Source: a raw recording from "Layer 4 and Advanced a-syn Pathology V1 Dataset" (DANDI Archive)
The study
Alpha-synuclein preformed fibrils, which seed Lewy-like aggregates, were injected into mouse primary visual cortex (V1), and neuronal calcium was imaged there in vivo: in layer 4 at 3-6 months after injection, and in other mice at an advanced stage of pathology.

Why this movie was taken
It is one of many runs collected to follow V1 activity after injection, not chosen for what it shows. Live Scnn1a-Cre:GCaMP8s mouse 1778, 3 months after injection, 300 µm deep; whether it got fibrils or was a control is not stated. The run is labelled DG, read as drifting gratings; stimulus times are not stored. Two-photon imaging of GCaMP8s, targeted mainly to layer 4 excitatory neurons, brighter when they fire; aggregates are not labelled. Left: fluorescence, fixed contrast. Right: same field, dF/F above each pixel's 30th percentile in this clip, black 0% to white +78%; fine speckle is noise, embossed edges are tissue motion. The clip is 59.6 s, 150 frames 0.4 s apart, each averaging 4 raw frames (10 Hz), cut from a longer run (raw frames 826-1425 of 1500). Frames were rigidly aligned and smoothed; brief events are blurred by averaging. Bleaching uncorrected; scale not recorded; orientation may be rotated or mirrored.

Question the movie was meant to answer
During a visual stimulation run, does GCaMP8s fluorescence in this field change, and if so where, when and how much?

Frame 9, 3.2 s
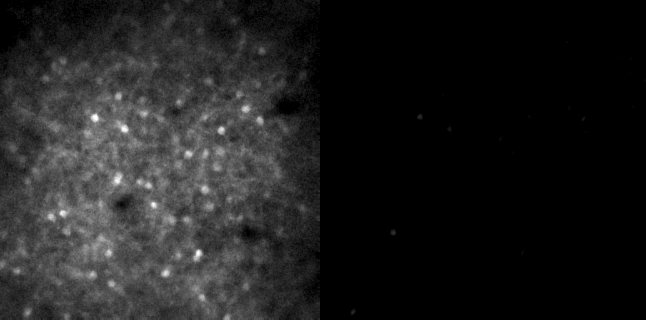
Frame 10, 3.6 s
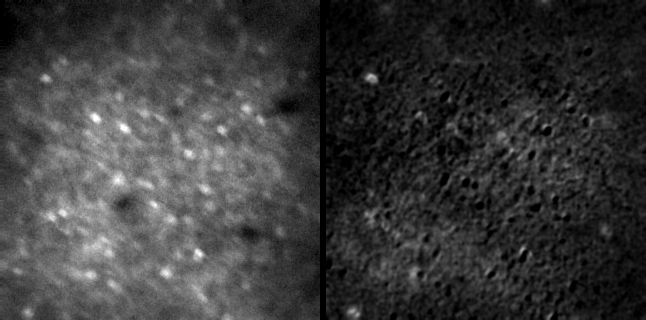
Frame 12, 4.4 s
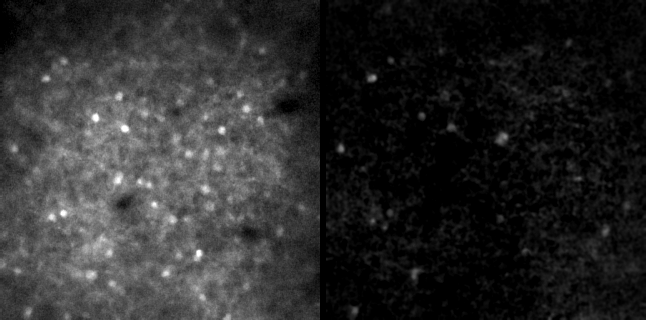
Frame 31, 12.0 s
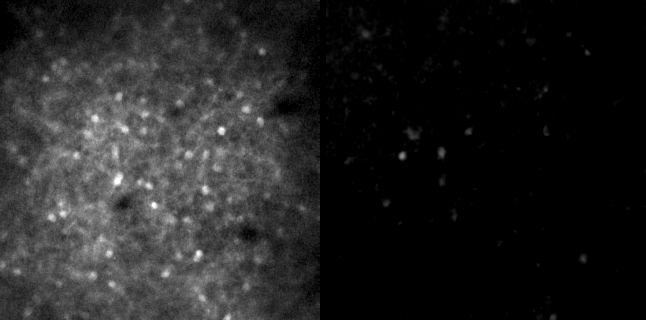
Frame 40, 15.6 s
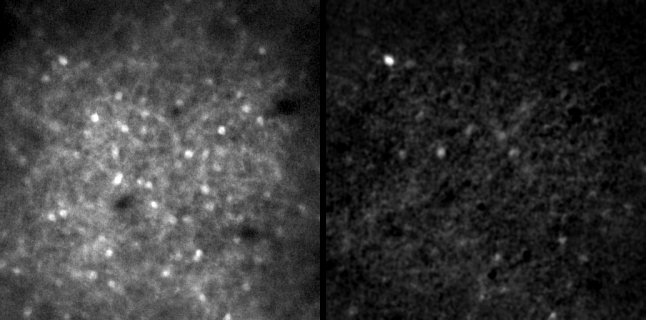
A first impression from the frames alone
A possible 32 s super-cycle: the 4 s neuropil lows, and which of them are missing, largely repeat eight beats later. Seen: the noted lows pair up 32 s apart: 2.8 with 34.8 s, 10.8 with about 43 s, 14.8 with 46.8 s and about 19 with 50.8 s. The beats expected at 6.8 and 38.8 s are both missing, as are those at 26.8 and 58.8 s. The weak dip near 22.4 s pairs with a full low at 54.8 s. The highest long-lag pattern match, 27.6 versus 59.6 s, is also exactly 32.0 s apart. Inference: eight grating conditions of 4 s each, shown in fixed order, would do this. Low depth would then be a property of the stimulus, not random arousal. Caution: if the weak dip is scored as missing, two second-half gaps both landing on first-half gaps has about a 1 in 7 chance. Several single-cell bouts do not repeat at 32 s: the soma above the upper pair at 17.6 s, the cluster near 16.8 s and the lower-margin soma at 32-36 s.

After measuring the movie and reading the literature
Stimulus-paced dimming seems to repeat after 32 seconds
In one minute of recording from one mouse's visual cortex, the whole field dims about every four seconds and all seven comparable beats match the beat 32 seconds later, dimmed or skipped, but none of five other recordings shows a clear 32-second repeat, so a fixed eight-picture sequence is possible but unproven.

The decisive tests cannot be run here: the stimulus order and behaviour are not stored, and the clip holds fewer than two 32 s cycles. What follows is one repeat in one clip.

The field dims and recovers on a 4 s beat (0.250 Hz). The dimming is nearly proportional to local brightness (24-31%), so it is a fall in indicator fluorescence rather than monitor light added to the image. It does not follow tissue motion, and no frames are duplicated. All six grating runs, from four mice, have the beat above a noise model. The simplest reading, an inference, is that layer 4 neuropil follows the grating on/off schedule. Grating-driven neuropil in mouse V1 is already published (PMC5519560).

The first reader saw the lows, and the skipped lows, recur eight beats later. The pixels agree for 7 of 7 pairs: five are dips in both halves and two are missing in both. Dip depths correlate at r = 0.95, family-wise p 0.012-0.019 within the clip, and the result survives dropping any beat or changing the dip definition. Against it, searching all six movies gives p = 0.108, and whole-trace tests that allow for the search give 0.18 and 0.22. The supporting claim about 27.6 versus 59.6 s fails: it is not the best long-lag match among cells or images.

Does it mean eight conditions in fixed order? That predicts the same lag in sister runs that share the script, and the same cells firing again 32 s later. In 0 of 5 other movies is the repeat clear; dip correlations run from -0.71 to 0.55, none significant. One, the same mouse a month later, gives partial support: a nominal 32 s excess (p 0.013) and a fit to this clip's dip template (p 0.013), neither corrected for five movies. The same mouse at 400 um does not. Cell firing at 32 s is at chance over six movies (Stouffer z 0.2), but the test reliably finds only strong planted tuning, so this null is weak. I put a fixed eight-step order at about 35%, and trial-to-trial or state variation with a partly chance match at about 55%.

Averaging and rigid alignment are unlikely to make selected beats vanish; the short excerpt, however, makes a coincidental repeat easier to find. In-order grating sequences are ordinary practice (PMC8397766, 12 directions in order), so even the eight-step reading would describe the experimenter's protocol. The one open point, that particular conditions abolish the off-phase low, needs the stimulus log and the full 150 s run.

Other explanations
1. Eight conditions of 4 s in fixed order (first reader), about 35%. For: exact 32.0 s lag, 7 of 7 pairs, and partial support in the same mouse a month later. Against: not clear in 0 of 5 others, opposite sign in other3, no cell repeat at 32 s (main z 1.2 and 0.5). Each movie might have its own script, so absence elsewhere is not decisive.
2. Fixed order with another number of conditions, about 5%. For: cell patterns in this clip peak at 24 s (z 2.7 and 2.2). Against: six-movie Stouffer z 0.0 and 1.1; the 30 s running baseline can raise similarity near 20-24 s.
3. Arousal or running removing some lows. No behaviour record; included in the favoured reading. Shoulder brightness is raised at missing lows 26.8 and 58.8 s but not at 6.8 and 38.8 s.
4. Light leak, motion, or spliced/repeated frames, under 3%. Averaging four raw frames attenuates but does not exclude aliasing of a fast rhythm; a 20% dip from that is unlikely (inference), and it would not by itself skip chosen beats.
5. Spontaneous slow rhythm with no stimulus, under 3%: the same 4 s beat in four mice.

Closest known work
PMC8397766 (opened) is nearest: mouse V1 two-photon imaging; one repeat is 12 grating directions presented in order, 2 s each with 4 s grey. Same: a fixed in-order sequence, which would give a built-in super-cycle. Differs: 12 conditions, 6 s beat, GCaMP6s, no fibrils; in the passages read, no neuropil super-cycle. Left as new: at most that specific off-phase lows are skipped, which is unproven.
PMC5519560 (opened): mouse V1 layer 2/3 neuropil follows drifting gratings and is more reliable than nearby somata; its stimulus-independent fluctuations are coherent over at least 200 um. Same: neuropil beat, and coherent state fluctuation as a rival for skipped lows. Differs: pseudo-random order, no long-lag repeat.
PMC9981605 (not opened, abstract): V1 responses to random versus predictably rotating gratings.
PMC8643497 (opened): cortical circuit function in an alpha-synuclein fibril model; the word search for grating and visual matched only its reference list.

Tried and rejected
Light leak, motion and duplicate frames: rejected. Whole-frame cell-pattern similarity by lag: dominated by slow bouts and the 30 s running baseline, so not used as proof of any cycle. A polynomial-detrended beat test gave the same lag shape in every movie and was discarded as a detrending artefact. The first beat-vector cell test failed its planted control (z32 0.3-1.3) and was replaced by the top-two-beats test. An apparent 16 s excess in beat vectors vanished in that test (Stouffer z -0.2; the companion test gave 1.8). Nominal beat-vector hits at 20 s in other5 and dip hits at 12 s in other3 show how easily single lags stand out. The stimulus beat has no common phase relative to raw frame number across movies, so sequences could not be aligned by time; template rotation was used instead. Predictions at 60.8 and 66.8 s fall outside the clip.

